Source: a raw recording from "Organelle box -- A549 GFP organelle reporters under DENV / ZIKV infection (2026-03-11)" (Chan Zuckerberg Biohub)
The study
Live A549 human lung adenocarcinoma cells, each well carrying one GFP-tagged organelle marker, were imaged in 3D every 6 h on a spinning-disk confocal, either uninfected or infected with Dengue or Zika virus. For this marker there are 9 Dengue fields, 9 Zika fields and 17 uninfected fields.

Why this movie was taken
It is one field of the Zika-infected well D6, recorded as part of a systematic collection and not chosen for what it shows. Left panel: GFP-tagged GOLGA2, a Golgi apparatus marker, as a maximum projection that may not span the whole cell depth (gamma 0.7, fixed contrast, brightest parts can saturate). Right panel: label-free phase of the same field, one plane, reconstructed from brightfield. Scale 0.353 µm per pixel. There are only 4 frames, at 0, 6, 12 and 18 h after the first; filming began a few hours after virus was added, and the dose is not given. No channel shows which cells are infected. Cells can move, divide or detach unseen between frames. Bleaching, drift and focus were not corrected. Fields of one well may overlap and are not independent replicates.

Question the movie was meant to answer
Do the distribution and brightness of the Golgi marker, and the look of the cells in phase, change over 18 h in a Zika-infected well, compared with Dengue-infected and uninfected wells?

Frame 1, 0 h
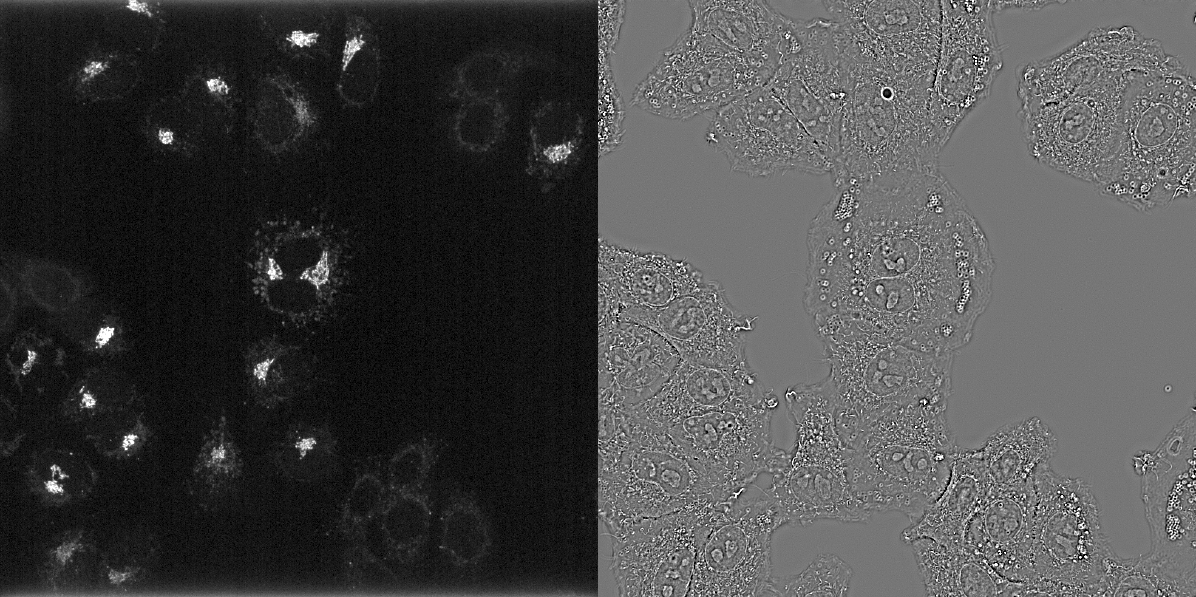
GOLGA2 (GM130) is a matrix protein of the cis-Golgi, where it helps tether vesicles arriving from the ER and link stacks into a ribbon. Microtubules and dynein normally gather that ribbon beside the nucleus, near the centrosome. From other work, Zika replicates on remodelled ER membranes, buds into the ER and leaves through the Golgi, where its glycans are processed and furin cleaves prM [PMC8648732]. The movie therefore asks whether infection disturbs an organelle the virus needs.

At this first time point, most A549 cells with strong marker keep a compact Golgi on one side of the nucleus, so their ribbon organisation looks largely intact. A large central cell, with two nuclei in phase, holds two dense Golgi masses in the clefts between them; failed cytokinesis or fusion could explain its two nuclei. Weaker GOLGA2-channel puncta surround both nuclei and coincide with phase granules there, so many may be lysosomes or other granules rather than Golgi ministacks. Larger droplets clustered near this cell's margin carry almost no marker, so they are probably a different compartment. A cell farther below has a looser, more scattered Golgi. Several others show only a faint rim around the nucleus; uninfected wells contain the same kind of cell, so low tag expression is likelier than viral dispersal.

In phase, the cells are spread in cohesive islands with clear nucleoli and granular cytoplasm, without widespread rounding. Infection is probably early, but cell-to-cell variation cannot be assigned to virus because infected cells are unmarked.

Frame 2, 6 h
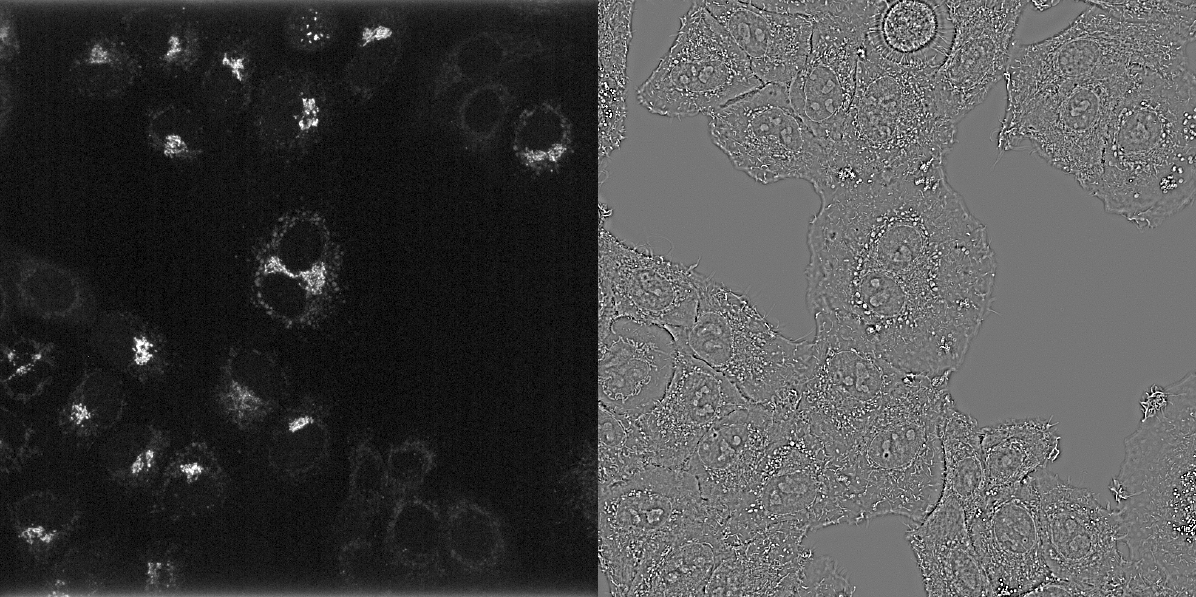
Most strongly tagged cells still hold their Golgi beside the nucleus, so there is no field-wide collapse of the ribbon, although several ribbons look more open and lobed. The cell just below the binucleate one has exchanged a compact Golgi for a dim, loose mesh. In the binucleate cell, the two Golgi masses are now joined by a thin strand between the nuclei, suggesting that its membranes are still being gathered and linked. Its large marginal droplets have mostly gone, and a ring of bright granules now closely surrounds the nuclei. Inward transport by dynein could explain this, but with one phase plane and a 6 h gap the granules cannot be shown to be the same ones. The GOLGA2 puncta, already around the nuclei at 0 h, sit on these granules, so many are probably lysosomal or autofluorescent rather than Golgi ministacks.

One cell at the upper edge has rounded up smoothly inside a halo of retraction fibres, and its marker is split into separate spots. Mitosis fits best, since CDK1 phosphorylates GM130 and the ribbon disassembles then [PMC8581157], and smooth rounded cell pairs in uninfected wells carry the same spotted marker; death remains possible. A cell at the left edge has replaced one compact Golgi with several pieces while remaining flat; division, reorientation or infection could explain this. The faint cells stayed faint, favouring low tag expression over progressive dispersal. The islands remain spread, without widespread cytopathic change.

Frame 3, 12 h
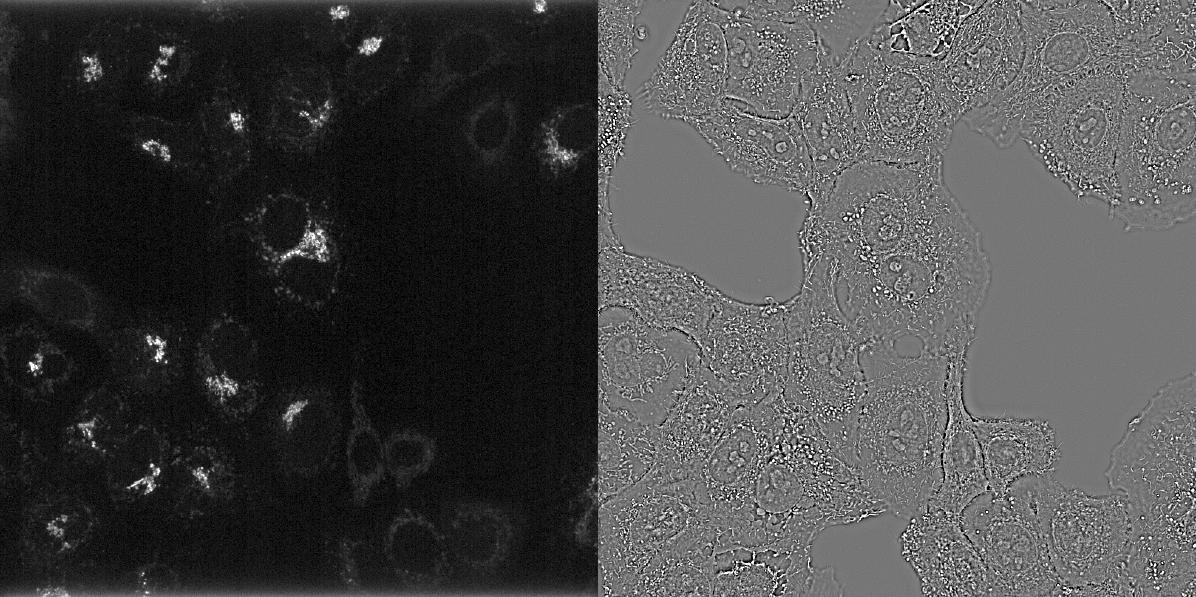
The Golgi is being remodelled cell by cell rather than dispersing across the field, and two cells have begun to lose contact with their neighbours. In the binucleate cell, the two joined masses have become one large mass with an arm between the nuclei, consistent with continued gathering along microtubules. Its puncta still coincide with phase granules around both nuclei, so they say little about how complete the gathering is.

The flat left-edge cell, in several pieces at 6 h, now has one compact Golgi beside its nucleus, and the Golgi below the binucleate cell, a loose mesh at 6 h, has condensed and brightened. Such recovery argues against steadily progressing, virus-driven fragmentation in these two cells. Three cells changed the other way: two neighbours in the lower-left island and one above the binucleate cell have ribbons drawn out into strands and beads, perhaps through migration, reorientation or early unlinking.

Where the rounded cell stood at the upper edge there is now a flatter, angular cell with a compact Golgi, possibly the same cell or a daughter after mitosis. Its borders have pulled back, leaving gaps crossed by thin strands. A cell at the lower edge has withdrawn from its neighbours in the same way, and its marker is in separate spots. This could be weakening adhesion or incomplete respreading. Elsewhere the islands remain spread, and one clear, vacuole-like oval below the binucleate cell is too little to call cytopathic vacuolation.

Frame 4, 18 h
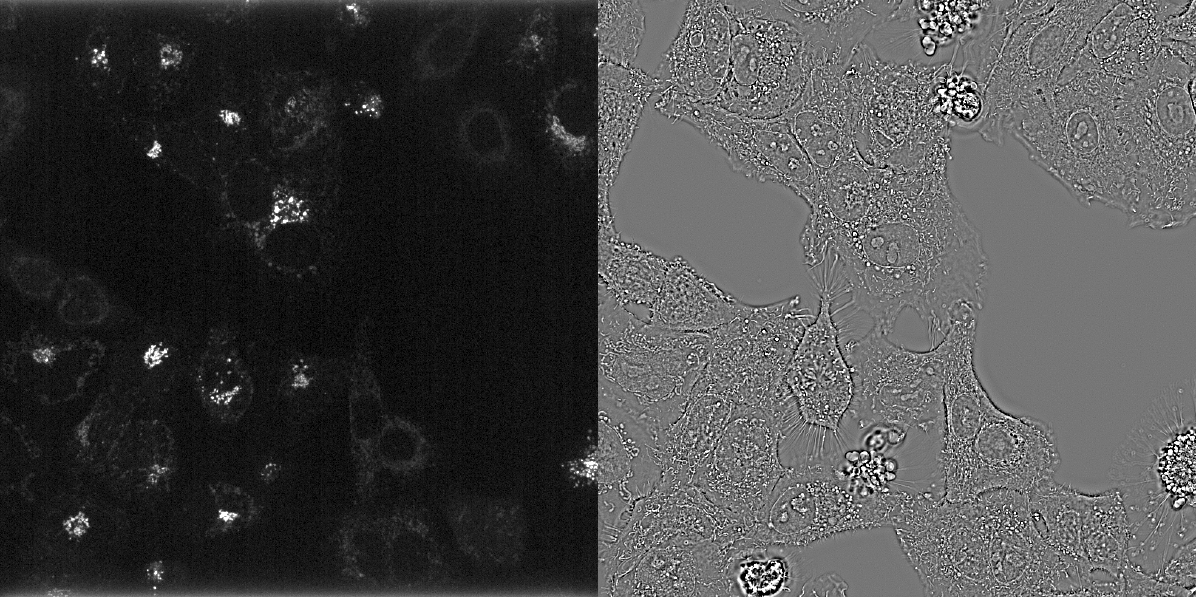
Some cells are now dying or detaching: about five have rounded up, most with clustered blebs or a coarse interior, and each coincides with spotted or clumped GOLGA2. Two lie where cells had pulled away from their neighbours at 12 h, and a third was a large spread cell at the right edge, so loss of adhesion probably led into rounding. Blebbing fits apoptosis, in which caspases are known to cut golgins and GRASP65 and break the ribbon. Rounded cells in the three uninfected fields examined are mostly smooth or paired, as in division, with no comparable group of blebbing cells, whereas another Zika field and a Dengue field have some. From other work, Zika makes A549 cells round from about 24 h [PMC9431523]. Infection is therefore a plausible cause, but these cells carry no infection label.

Golgi remodelling also reaches attached cells, in two forms. The binucleate cell keeps its Golgi between the nuclei, but the mesh has become coarse, rounded spots, suggesting ribbon unlinking or swelling. The neighbour below, whose Golgi had condensed at 12 h, has drawn in, leaving retraction fibres, and its Golgi is now beads. By contrast, the three cells with stranded ribbons at 12 h now appear to have faint, dispersed signal while still flat. Other Golgi stay bright in the same frame, so general bleaching or focus loss does not explain this; local loss or spreading of GOLGA2 could. Other work reports diffuse GM130 in Zika- and Dengue-infected Vero and BHK-21 cells at 48 h [PMC8648732]. Many Golgi remain compact, so disruption is patchy.

The vacuole-like oval noted at 12 h now looks more like a gap opening between cells.

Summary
GOLGA2 (GM130) helps tether vesicles at the cis-Golgi and supports a ribbon that microtubules and dynein normally gather beside the nucleus. From other work, Zika assembles at the ER and matures through the Golgi. At 0 h most strongly tagged cells had compact ribbons in spread islands. At 6 h one cell had rounded smoothly with spotted marker, probably in mitosis; a flat left-edge cell had a fragmented Golgi, the cell below the binucleate one had a loose mesh, and the binucleate cell's two Golgi masses had become joined. By 12 h those masses were one and the two disturbed Golgi were compact again, but three other ribbons had been drawn into strands and two cells at the field's edges had pulled away from their neighbours. By 18 h about five cells had rounded, most with blebs or a coarse interior and with spotted or clumped marker. The three stranded Golgi appeared faint and dispersed in flat cells, while a retracting cell and the still-spread binucleate cell held separate spots. Other ribbons stayed compact, so remodelling was first variable and partly reversible, then accompanied by patchy loss of adhesion.

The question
Partly, yes. Golgi distribution and phase appearance both change in this field, mostly between 12 and 18 h. The share of bright marker area lying in large pieces (over about 12 µm²) falls from 98% to 84%. In another Zika field it falls from 89% to 69% and in a Dengue field from 89% to 71%, while three uninfected fields stay near 90% (87 to 92, 98 to 90 and 93 to 91%). A stricter brightness cut shows a decline in uninfected fields too, but a smaller one. Clustered blebbing cells at 18 h appear in both Zika fields and the Dengue field; rounded cells in the uninfected fields are mostly smooth or paired, as in division. This fits an infection effect but does not separate Zika from Dengue, and six fields from four wells, with no infection label, cannot prove it. Whole-field marker signal falls about 20% here and 12% in the other Zika field, against −5 to +22% in uninfected fields and +24% in Dengue. These totals are not corrected for cell number or saturation, so they do not measure GOLGA2 loss per cell.

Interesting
1. Attached cells lose ribbon order in two ways: coarse bright spots in the binucleate and retracting cells, and faint dispersal in three flat cells whose ribbons were strands at 12 h. Both changes are clear; their causes are uncertain. Spots might be unlinking before death, and dispersal a Golgi stress response, since diffuse GM130 is reported in infected Vero and BHK-21 cells [PMC8648732]. Imaging every 10 min with a caspase reporter and viral-antigen staining would show which cells are infected and the order of events.

2. Many puncta in the binucleate cell are probably not Golgi. They coincide with phase granules around the nuclei at every time point, already at 0 h, whereas the large marginal droplets seen then carry almost no marker. The coincidence is firm, the identity is not: lysosomes holding degraded tag or autofluorescence are moderate guesses. Whether the marginal droplets themselves moved inward is uncertain. LysoTracker, a lipid dye, endogenous GM130 staining and untagged cells would test it.

3. Faintly tagged cells cluster mainly in the right-hand islands and mostly stay faint. Uninfected fields hold similar faint clusters, so infection is not needed to make them. Clonal silencing of the tag is a moderate guess; their diffuse rim might be background or mislocalised protein. Endogenous GM130 staining and subcloning would distinguish these and prevent low expression being scored as dispersal.

